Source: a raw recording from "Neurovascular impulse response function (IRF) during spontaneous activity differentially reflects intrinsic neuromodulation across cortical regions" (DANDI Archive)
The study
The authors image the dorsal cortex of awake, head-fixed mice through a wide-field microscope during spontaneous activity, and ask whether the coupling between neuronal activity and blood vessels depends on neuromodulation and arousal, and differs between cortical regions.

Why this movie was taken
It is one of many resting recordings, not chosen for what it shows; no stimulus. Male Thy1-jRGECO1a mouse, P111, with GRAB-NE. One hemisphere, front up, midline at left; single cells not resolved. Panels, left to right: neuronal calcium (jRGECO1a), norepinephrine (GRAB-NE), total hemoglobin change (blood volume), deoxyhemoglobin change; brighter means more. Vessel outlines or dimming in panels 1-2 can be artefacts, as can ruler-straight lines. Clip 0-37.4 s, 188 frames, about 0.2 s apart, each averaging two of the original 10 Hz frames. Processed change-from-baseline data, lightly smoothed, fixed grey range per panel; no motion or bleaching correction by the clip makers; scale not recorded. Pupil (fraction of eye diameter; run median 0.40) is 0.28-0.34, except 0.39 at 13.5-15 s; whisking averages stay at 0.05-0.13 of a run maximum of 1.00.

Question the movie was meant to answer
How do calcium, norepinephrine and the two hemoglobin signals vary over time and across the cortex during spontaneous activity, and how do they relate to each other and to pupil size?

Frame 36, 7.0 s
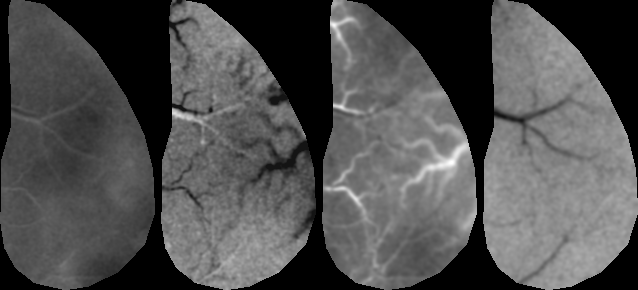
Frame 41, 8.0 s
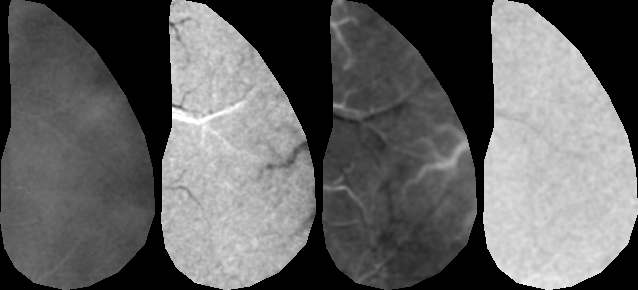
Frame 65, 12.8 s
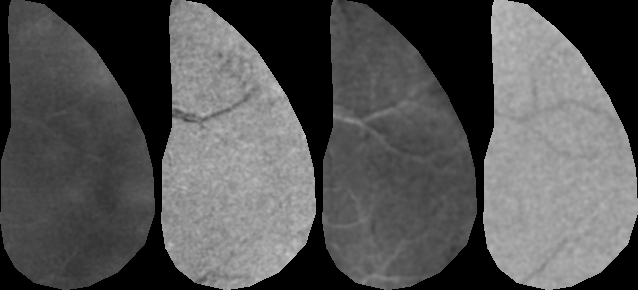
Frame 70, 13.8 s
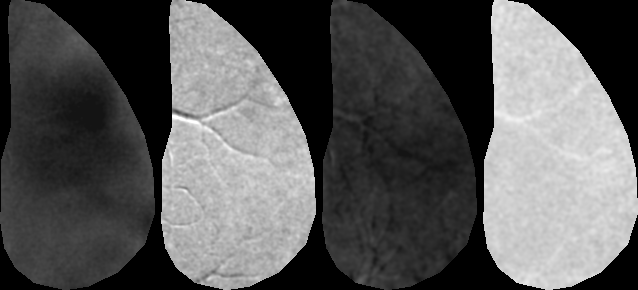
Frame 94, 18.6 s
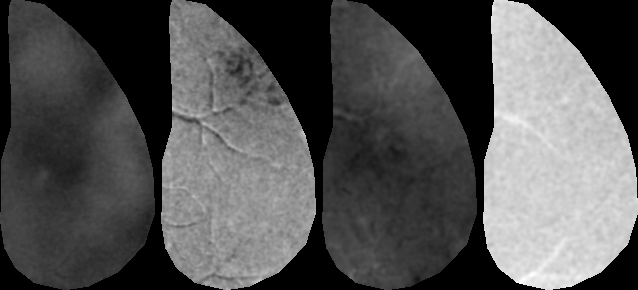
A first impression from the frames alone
Lateral neurons tend to fire as each medial-central burst ends, as a handover rather than just being spared. Seen: the lateral band stays quiet during broad bursts, then a lateral patch lights up about 1-2 s later. This follows the bursts at 5.2 s (7.0-7.6 s), 8.2 s (9.6-10.6 s), 12.0 s (13.0-13.4 s, weak), 20.6 s (21.2-22.4 s) and 29-33.6 s (34.2-35.4 s), and faintly the 27.6 s burst (28.8 s). The notes treat sparing and lateral firing as separate facts. Established: antagonistic resting networks are known in mouse cortex. Inference: a fixed order suggests release from inhibition or a rotating sequence, not independent competition. Lateral firing also occurs at 1.0 and 19.0-19.6 s, so a burst is not its only trigger. Residual blood in the lateral artery could distort the decay phase.

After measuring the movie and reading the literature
Outer cortex shows no after-burst handover of activity
In a resting mouse, the outer strip of cortex joins large bursts at about half strength and is not brighter in the two seconds after bursts than at other quiet times; only a weak tendency to lag the central cortex recurs, in other recordings and not in this one.

Not run, because the clips do not allow it: whole-run statistics, uncorrected fluorescence, and any test of inhibition.

The reader proposed that lateral cortex stays quiet during central bursts and fires as each ends. The patches are real. The rule is not supported.

Lateral cortex joins the two large bursts at about half the central amplitude, with zero-lag correlation 0.85. After offset, lateral minus central becomes positive, largely because central falls. Against equally quiet times, the lateral band is unchanged over 0.4-2 s in the main movie (0.45 against 0.45%, p 0.53; 6 of 8 bursts usable), as are its brightest spot and its focality. None of the six movies shows an excess in that window (p 0.13-0.64). A 1% transient would have been detected in the main movie by the quiet-time test, though only five offsets were usable. Smaller or occasional effects remain possible.

Of nine lateral-only flashes in the main movie, three come only before bursts, two only after, one both, and three neither. The two strongest come before bursts. This removes the fixed order but does not show that lateral flashes trigger bursts: pooled pre-onset activity is not raised.

Several measurements lean the other way. The lateral mean is slightly high 0.4-1.0 s after offset in the main movie (p 0.063), and clearly so in rec_16123971 (p 0.005), without becoming more focal. Residual correlations skew late in three of six movies. With the region chosen only from other mice, posterior-lateral cortex lags central in five of six movies (pooled p 0.004), but the main movie gives zero. A broad lag or slow tail explains these better than a separate patch; that is inference.

Averaging pairs of frames to 0.2 s and light smoothing cannot create 1-2 s ordering, but the 37 s excerpt gives only eight bursts, and choosing stills around bursts can. The fixed grey scale also makes lateral patches stand out when central cortex is dark. Blood correction matters: vessel outlines brighten after bursts, and the main-movie lag changes sign with the assumed hemoglobin weight.

The best account is graded recruitment with additional local flashes at varied times. Their cause and independence are untested. The nearest paper opened, PMC10991327, already describes travelling waves, including retrosplenial-lateral waves either way under anesthesia. What might be new is only a weak awake lag, absent from the movie that prompted the claim. The source paper could not be read; its record does not mention this ordering.

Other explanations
1) Broad travelling recruitment, posterior-lateral cortex trailing by several hundred ms. For: positive in 5 of 6 movies with region chosen from other mice, pooled p 0.004; visual leads central in 5 of 6. Against: 0.00 in the main movie; no sustained post-offset excess. About 20% as an important contributor.
2) Handover or release from inhibition. Against: 0 of 6 movies at +0.4-2 s; no focal excess. For: nominal early rises in 1 of 6 movies, near-threshold in the main one. No test of inhibition was possible. About 4%.
3) Lateral flashes trigger bursts. For: 3 of 9 flashes come only before bursts; rec_16124019 pre-onset focality p 0.018 uncorrected. Against: pooled pre-onset lateral signal not raised (p 0.94-0.995); main pre-onset p 0.89. About 2%.
4) Residual blood correction. Vessel outlines brighten after bursts and the main-movie lag changes from -0.32 to +0.31 with assumed HbT weight, so its sign is undetermined. The strongest flashes persist at all weights, but weak post-burst ones move or drop out. About 2% as main cause.

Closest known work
Nearest: PMC10991327 (opened in passages). Wide-field mouse calcium split into standing and travelling waves; under anesthesia, central and peripheral cortex alternate, and a wave runs from retrosplenial to lateral cortex or vice versa. Same: medial/lateral ordering. Differs: that statement is under anesthesia and not burst-offset triggered. Left as new: at most a weak posterior-lateral lag in awake mice.
PMC5648115 (opened in passages): Thy1-GCaMP6 delay maps; anterior-posterior delays up to about 0.08 s under anesthesia, absent in wakefulness. Differs: shorter lag, other axis, global-signal reference.
PMC11177117 (opened in passages): similar two-fluorophore system; passages read describe hemoglobin correction for green fluorescence. Its identity with this dataset's pipeline is not established.
PMC3928052 and PMC5206542 could not be opened.

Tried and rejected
Patch-contrast peak detector: jumps to neighbouring areas during bursts; replaced by band mean, brightest spot and focality. Zero-lag residual correlation: late skew p<0.05 in 3 of 6 movies, 0.071 in main; not matched by burst-triggered excess. Lag kernels: too noisy to tell tail from bump. Posterior-lateral region chosen by eye (pooled 0.194, p 0.00015): replaced by leave-mouse-out choice, which shrank it (0.163, p 0.004). Not possible: raw fluorescence without hemoglobin correction, whole runs, EEG, manipulation of inhibition.

